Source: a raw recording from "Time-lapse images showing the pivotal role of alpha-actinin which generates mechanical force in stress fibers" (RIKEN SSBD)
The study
The authors examine the actin crosslinker alpha-actinin in mouse C2C12 myoblasts, comparing cells expressing an shRNA against all four isoforms (a knockdown, not a knockout) with cells expressing a non-targeting shRNA. The collection holds confocal time-lapse of stress fibers, FRAP of GFP-actin, and phase-contrast migration movies on glass or 2.3 kPa polyacrylamide gel.

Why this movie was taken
It is one of several recordings for a single-cell migration assay, here knockdown cells seeded sparsely on fibronectin-coated glass and grown overnight. Grey is phase contrast (Nikon BioStation IM, 37 C, 5% CO2); there is no fluorescence. Single panel, 25 frames, 10 min apart, 0 to 240 min; 0.441 µm per pixel, field 353 x 265 µm. No stimulus or drug is recorded. Of 7 focal planes 2 µm apart, the sharpest overall is shown throughout. Contrast is fixed, so bright halos can clip; drift and background are uncorrected. Stationary blurred rings or shading are probably out-of-focus material or optics, and whole-field brightness changes are probably instrumental (both inferred). The recording was not selected for any event.

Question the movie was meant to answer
How do the shape and position of sparse alpha-actinin knockdown cells on glass behave over 4 h, for comparison with control cells and with the soft gel?

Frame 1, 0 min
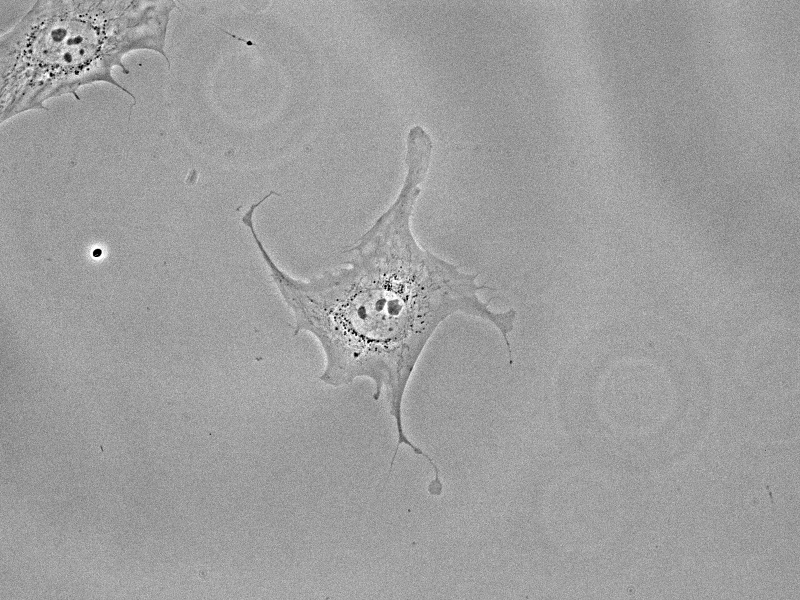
A single alpha-actinin knockdown myoblast is stretched over fibronectin-coated glass without committing to one direction. About 160 µm from tip to tip, it sends out several arms: a blunt, broad one, and thinner ones that end in branched or bulbous tips, which look like adhesions left holding as the cell body pulled away. Between the arms its margin bows inward, as expected when a contractile cortex spans separate anchored points.

Normally, actin polymerization pushes the front forward, integrins grip fibronectin, and myosin II pulls on stress fibers to bring up the body and free the rear. Alpha-actinin crosslinks those filaments and helps couple them to adhesions, so depleting it could weaken tension, adhesion turnover or the choice of a front. The knockdown is partial, and phase contrast shows neither actin nor adhesions directly, so the test is how shape and position change over 4 h.

The cell looks healthy and in interphase: its nucleus is oval with distinct dark nucleoli, ringed by dense granules that are probably lysosomes or lipid droplets. A second myoblast, partly in view, has a similar nucleus and a scalloped edge with fine fibers. Whether each arm is growing or retracting cannot be told from one frame, and without control cells this shape cannot be blamed on the knockdown.

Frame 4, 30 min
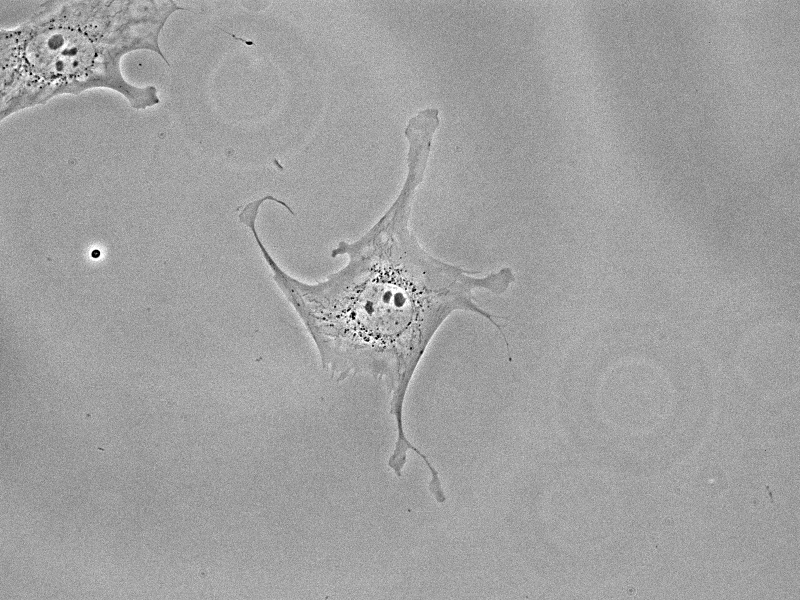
The myoblast is protruding from several tips at once, so no front has won yet. The blunt arm advances about 8 µm and fans out, probably by actin assembly at its tip. On the opposite arm, one fine fiber fills out into a small lobe while the bulb beside it elongates. Thin processes can therefore become protrusions again: the earlier reading of such tips as adhesions simply left behind was too passive. Existing fibers probably offer attached, membrane-covered tracks for this regrowth. The neighbouring myoblast does the same, turning a thin fiber into a broad paddle.

Retraction runs alongside. On one flank a new paddle grows while the arm next to it shrinks to a thread, suggesting the two compete for actin or membrane. The margin between the lower arms pulls in, leaving short retraction fibers, which suggests that contractility persists despite the knockdown. In other work, depleting all alpha-actinin isoforms lowered traction on the substrate without lowering myosin activity in stress fibers [PMC11347286]. The nucleus shifts only about 4 µm toward the blunt arm: the edge remodels far more than the body moves.

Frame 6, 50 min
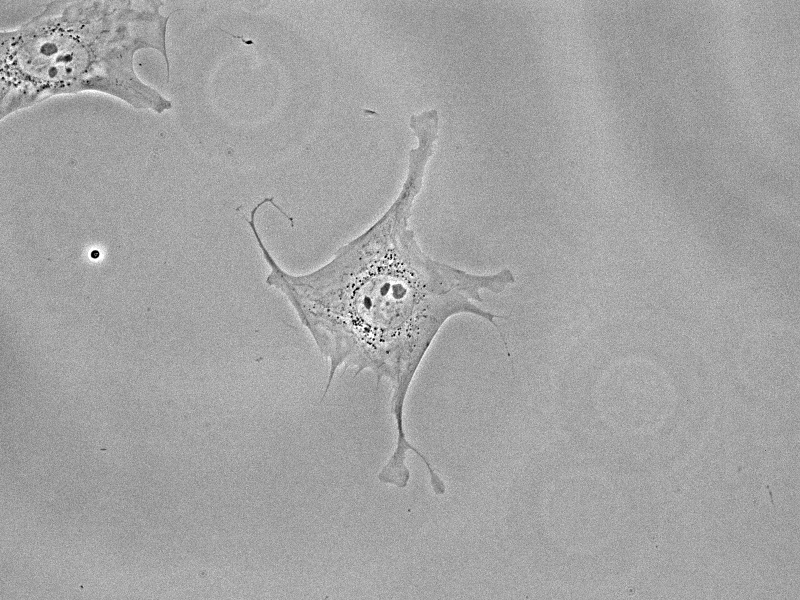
The myoblast gives up one arm within a single 10-min step. The fan at the tip of its hooked arm, spread at 30 min, is gone by 40 min, and only a branched thread remains. The curved end of that thread stays in place, so its contacts with the fibronectin hold while the lamella between them collapses. A small lobe appears at the arm's base by 40 min and persists, probably new protrusion using the returned actin and membrane, though simple pooling of cytoplasm is possible. Nearby, a short stub is absorbed into a smooth, taut margin.

Elsewhere, the lower arm's small lobe widens and advances about 6 µm while its sister branch shortens slightly, consistent with competition between tips. One spike on the lower margin reaches beyond the old edge, so it is growing outward, not just left behind by retraction.

The blunt arm has stalled in length, yet the nucleus shifts another 3–4 µm toward it. Body and edge are therefore only loosely coordinated; the cause is not visible here.

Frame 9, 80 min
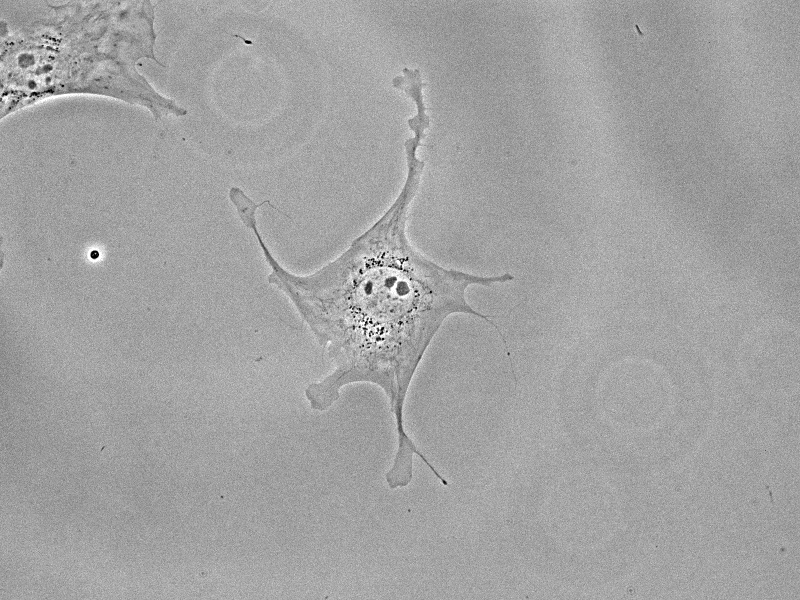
The myoblast is redeploying protrusion among its old arms, and the clearest example is the forked lower arm. By 60 min the established lobe thins while a lobe swells on its sister branch; by 70 min the sister carries a fan and the first is a thread; by 80 min they have swapped back. This alternation strengthens the case for competition over a shared supply of actin, membrane or Rac-type signalling, though none is visible here.

The hooked arm regrows from the bend of its thread, so "gives up" at 50 min was too final: the retained contacts kept a site for renewed spreading. A spike on the lower margin likewise swells into a paddle.

The blunt arm resumes after 60 min, advancing about 18 µm, but its fan then narrows into a ragged shaft. The nucleus follows by only about 4 µm and turns roughly 20°, judging from its nucleoli, so the cytoskeleton is probably twisting it as well as pulling it. This sustains a weak bias toward the blunt arm, while adhesions on the others probably still restrain the body.

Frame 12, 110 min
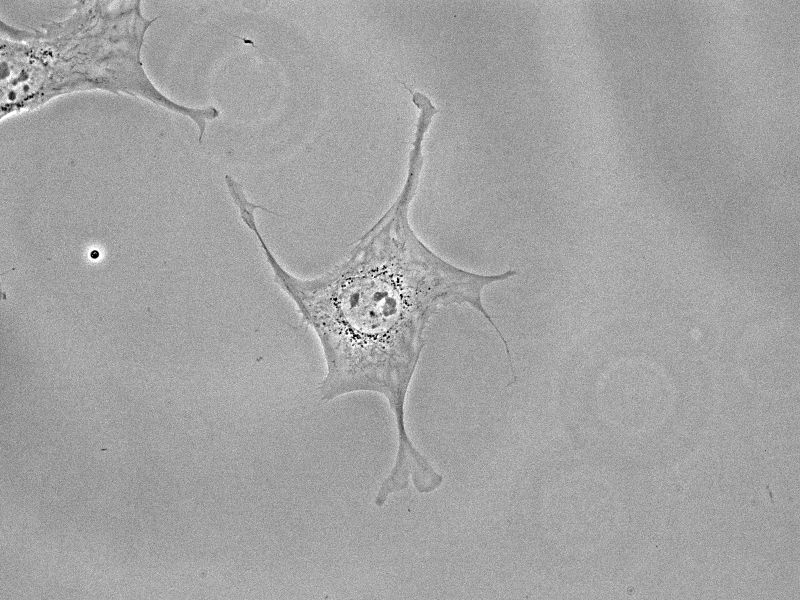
The myoblast loses its weak bias toward the blunt arm. That arm pulls back roughly 12 µm by 90 min, leaving a compact retraction bulb on a fiber, probably where contraction outpaced the release of distal contacts; by 110 min a small lobe has regrown there. The nucleus stays put until 90 min, then moves about 8 µm diagonally, away from this arm and toward the lower flank paddle, undoing more than half of its earlier advance. That order suggests lost pull from the blunt arm let tension elsewhere win, though a force change cannot be seen.

The body fills in toward that paddle, which collapses into a ragged corner between 100 and 110 min. On the forked arm, the dormant branch regains a fan while its sister still extends, so the competition I proposed is not strictly either/or. The hooked arm narrows but stays anchored.

The neighbour extends an arm about 14 µm while its nucleus moves the opposite way: protrusion and body movement are poorly aligned there too.

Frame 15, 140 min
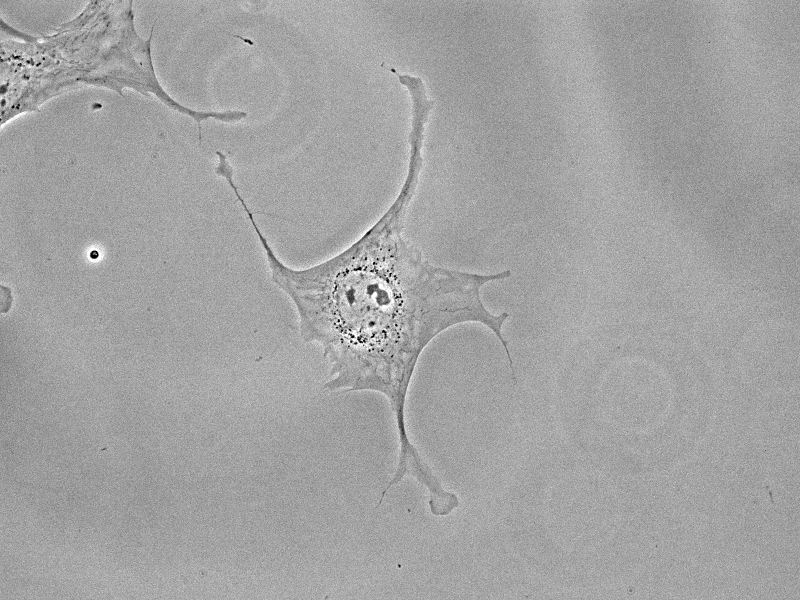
The myoblast keeps lengthening its arms through cycles of extension, collapse and refilling, while its body stays almost in place. On the arm opposite the fork, protrusion runs out along a fine fiber by 120 min, collapses to a beaded thread by 130 min, and a fan behind it advances again by 140 min. One branch of the forked arm does much the same, yet its tip ends about 14 µm farther out. Contacts at the thread ends probably hold, so little ground is lost. Both arms collapse in the same step, perhaps from a shared pulse of contraction, though one coincidence is weak evidence.

The other fork branch shrinks to fibers, favoring competition again. The side arm facing away from the neighbour widens into a two-cornered web, and margins between arms become smooth arcs, suggesting tensioned peripheral bundles. The nucleus moves only about 4 µm, consistent with opposing arms balancing each other's pull.

The neighbour's arm grows about 13 µm; the two cells' tips approach without touching.

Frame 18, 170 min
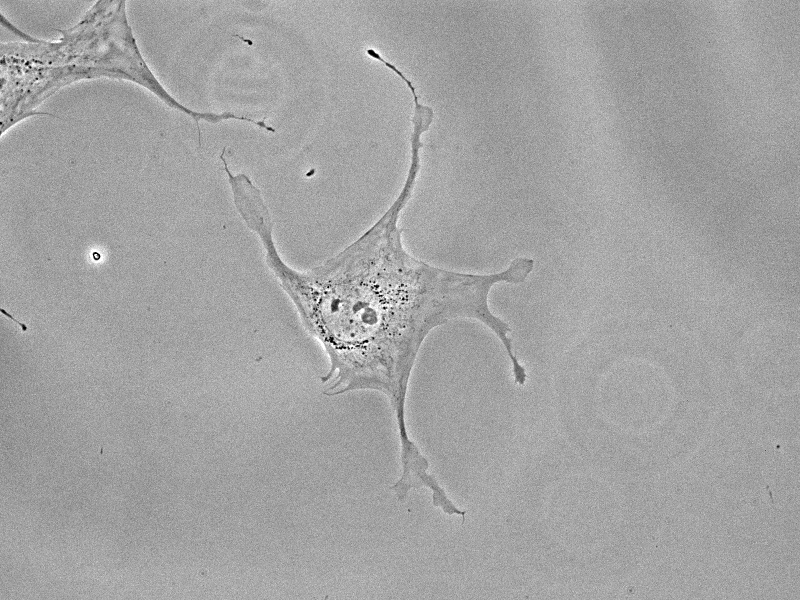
The myoblast is running further cycles of extension, collapse and refilling, now slightly out of step between arms. The blunt arm opposite the fork and one fork branch each push a fan about 17 µm outward by 150 min, leaving thin, uneven shafts behind. By 160 min both fans have condensed into dark, compact tips. This repeats the 130 min coincidence, modestly strengthening the shared-pulse idea. Yet in that same step the blunt arm's tip goes about 11 µm farther while the fork's pulls back about 10 µm, new lamella already webs both fork branches, and the once-hooked arm nearest the neighbour swells into a paddle. Any shared pulse is therefore not acting uniformly; similar arm-by-arm rhythms could also explain the match. On the blunt arm, a new lobe forms far behind the collapsed tip only by 170 min.

The side arm's web resolves into two arms: one corner extends about 12 µm, and the other fills in its old fiber.

The nucleus shifts about 8–9 µm toward the opposite flank as that margin straightens and draws in, while granules spread toward the side arm. Contraction probably reshapes the body, but the anchored arms still prevent sustained travel.

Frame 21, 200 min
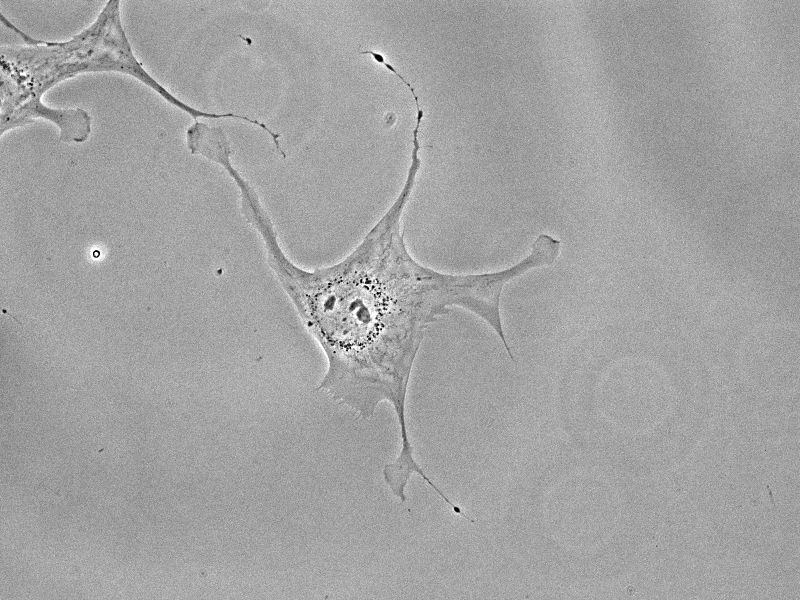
The myoblast now puts protrusion into its neighbour-facing arm, whose paddle advances about 29 µm and overruns its own fiber. The neighbour holds a fine fiber of its own toward this arm; the paddle comes close alongside it by 190 min, then by 200 min covers it and nearly reaches the neighbour's shaft. Phase contrast cannot show whether a junction forms or one process crosses the other. One side-arm corner also gains about 15 µm, while its partner shrinks to a bulb by 180 min and loses about 12 µm. Its distal contact probably let go, so threads do not always hold ground.

The fork alternates again: a fan runs to its far tip by 180 min and collapses. The other branch has by then lost most of its old fiber, and a lobe that buds at the fork by 190 min grows out along a new line by 200 min, so not every refilling follows a surviving thread. The arm opposite instead thins more slowly and does not refill, which favors local, arm-by-arm cycles over my shared-pulse idea.

The lower corner regrows a lamella, whose edge turns ragged by 200 min. The nucleus shifts only about 2 µm, so competing anchors probably still hold the body.

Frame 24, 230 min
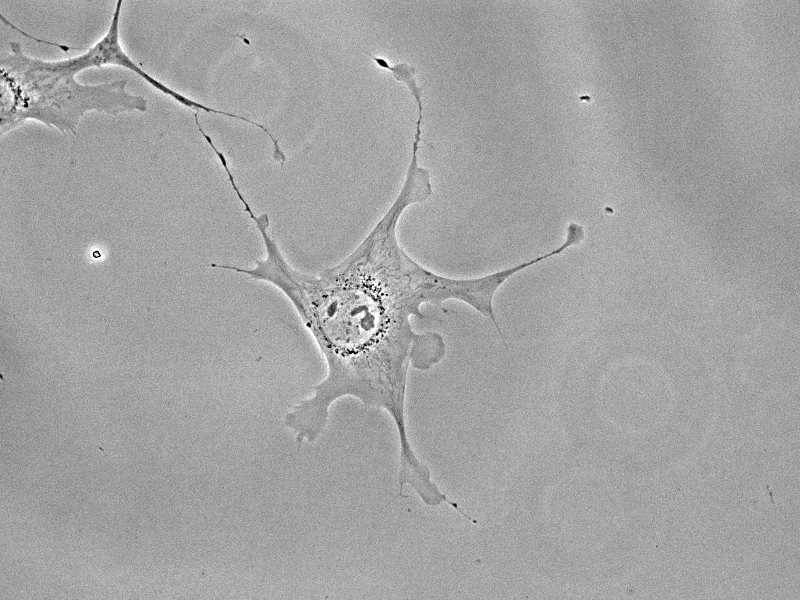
The myoblast loses its neighbour-facing paddle soon after reaching the neighbour: by 210 min its end collapses and by 220 min the arm is a beaded thread, joined to the neighbour's shaft where the neighbour's own fiber had been, so the last stretch may belong to either cell. The neighbour's contacted arm thins and darkens too, while a lobe it began earlier broadens from its body. This fits contact inhibition of locomotion, but the first cell's untouched arms collapse similarly, so one encounter cannot establish it. Lobes on the arm's flank grow into a separate paddle near its base, which itself shrinks to a spike by 230 min.

The arm opposite the fork does refill, so my 200 min note judged too early. A lobe appears midway at 210 min and reaches near the terminal bulb by 230 min, about 30 µm outward, while another swells near the base. At about 1.5 µm per min this is slightly slower than the growth-cone-like actin waves that travel along neurites at 2–3 µm per min [PMC4805541]; similar waves probably drive refilling here.

The fork switches branches again, and paddles grow from the lower corner and from a flank that has turned scalloped. The nucleus moves about 3 µm: protrusion is plentiful but remains unconsolidated.

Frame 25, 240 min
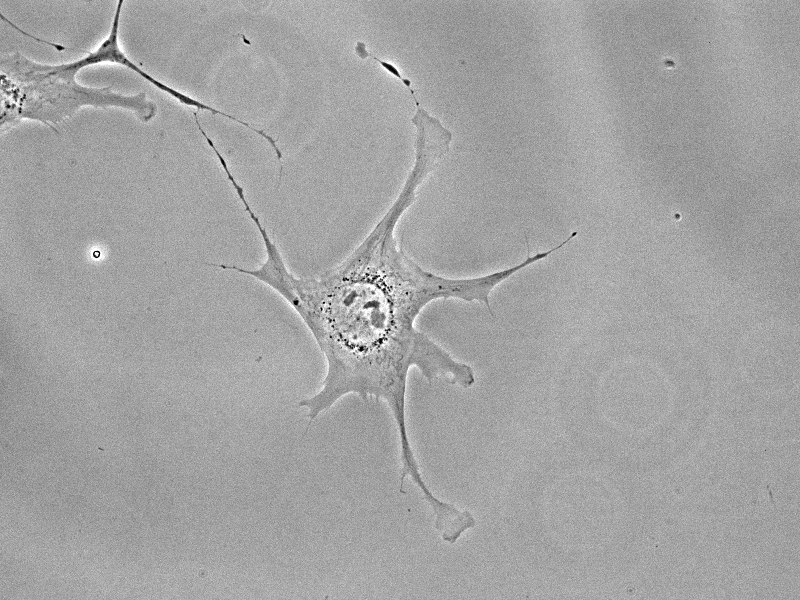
The myoblast pushes two successive lamellar fans out along the arm opposite the fork. The proximal fan travels about 27 µm in 10 min. The distal lobe near the terminal bulb is replaced by a small one just beyond it, along the fiber already there. This supports the idea of actin waves, though the distal lobe could have collapsed and a new one formed.

The fork's fan likewise runs about 15 µm along its thread, leaving a thinner shaft behind. The flank paddle lengthens by about 20 µm into a new arm as the lower-corner paddle beside it shrinks to a ragged corner and the side arm's tip lobe collapses, again consistent with competition. The neighbour-facing arm stays a taut thread at the neighbour's shaft.

The nucleus shifts about 5 µm toward the side arm and rotates slightly, so the cytoskeleton still pulls on it. After 4 h this knockdown cell protrudes and contracts vigorously without choosing a lasting front; only control cells can show whether alpha-actinin loss is responsible.

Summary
This alpha-actinin knockdown myoblast spends 4 h protruding in several directions without choosing one. Its arms extend, collapse to beaded threads and often refill, while the body stays almost in place. At 0 min the cell is multipolar, spanning about 160 µm. By 40 min its hooked arm has collapsed to an attached thread, which later regrows and becomes the neighbour-facing arm. The blunt arm advances until 80 min, then loses its lead; the nucleus reverses after 90 min. From 60 min the fork's two branches often alternate but sometimes fill together, so limited actin, membrane or signalling may be shared. Several arms lengthen over successive cycles, suggesting that distal contacts hold ground, although a side-arm tip and one fork fiber let go by 180 min. The neighbour-facing arm reaches the other cell by 200 min and is a thread by 220 min. Fans run outward along the blunt arm and fork at 230–240 min. The cell ends spanning about 220 µm. Actin assembly, adhesion and myosin contraction probably drive these changes, but none was imaged directly.

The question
The movie answers partly. On glass, this cell remains multipolar and highly dynamic but barely migrates: the nucleus ends only about 8 µm from its start, after a longer wandering path. Frames at 50, 140 and 200 min show arms extending, thinning and refilling without one becoming a lasting front.

In companion recordings on glass, two control cells were long spindles, protruding mainly at their ends, with nuclei displaced about 25 and 47 µm. A third control, which later divided, was multi-armed. Five knockdown cells were mostly multi-armed and moved about 5–53 µm. A multipolar shape may therefore accompany knockdown, but this cell's lack of travel is not typical of it. Beaded threads and outward-running fans occur in controls too, so they do not need alpha-actinin loss. Other work finds lower traction without lower myosin activity after depletion, and faster fibroblast migration with fewer crosslinkers [PMC11347286]; force was not measured here. These few cells cannot establish an effect, and the soft gel was not compared.

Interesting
1. Fans travel outward along existing arms, fastest at 230–240 min, about 2.6 µm per min. This matches actin waves in neurites, which move at 2–3 µm per min and widen the shaft [PMC4805541]. Moderately sure about the travel, less about the mechanism. Image LifeAct at 10-s intervals, with and without Arp2/3 inhibition, in knockdown and control cells.

2. The neighbour-facing paddle meets a fine fiber held out by the neighbour at 190–200 min, then collapses; a thread still joins the neighbour's shaft at 240 min. This could be contact inhibition with residual adhesion, or an ordinary collapse over a crossing process. Low confidence. Score many contacts against contact-free collapses and image N- or M-cadherin.

3. The nucleus becomes about 20% larger in outline, from roughly 440 to 535 µm², slightly rounder, and turns roughly 40°. This could reflect changing cytoskeletal tension, flattening or cell-cycle progress; some cells in companion recordings divide. Fairly sure of the outline and rotation, unsure of volume. Combine a nuclear marker and FUCCI with confocal stacks, then inhibit myosin.

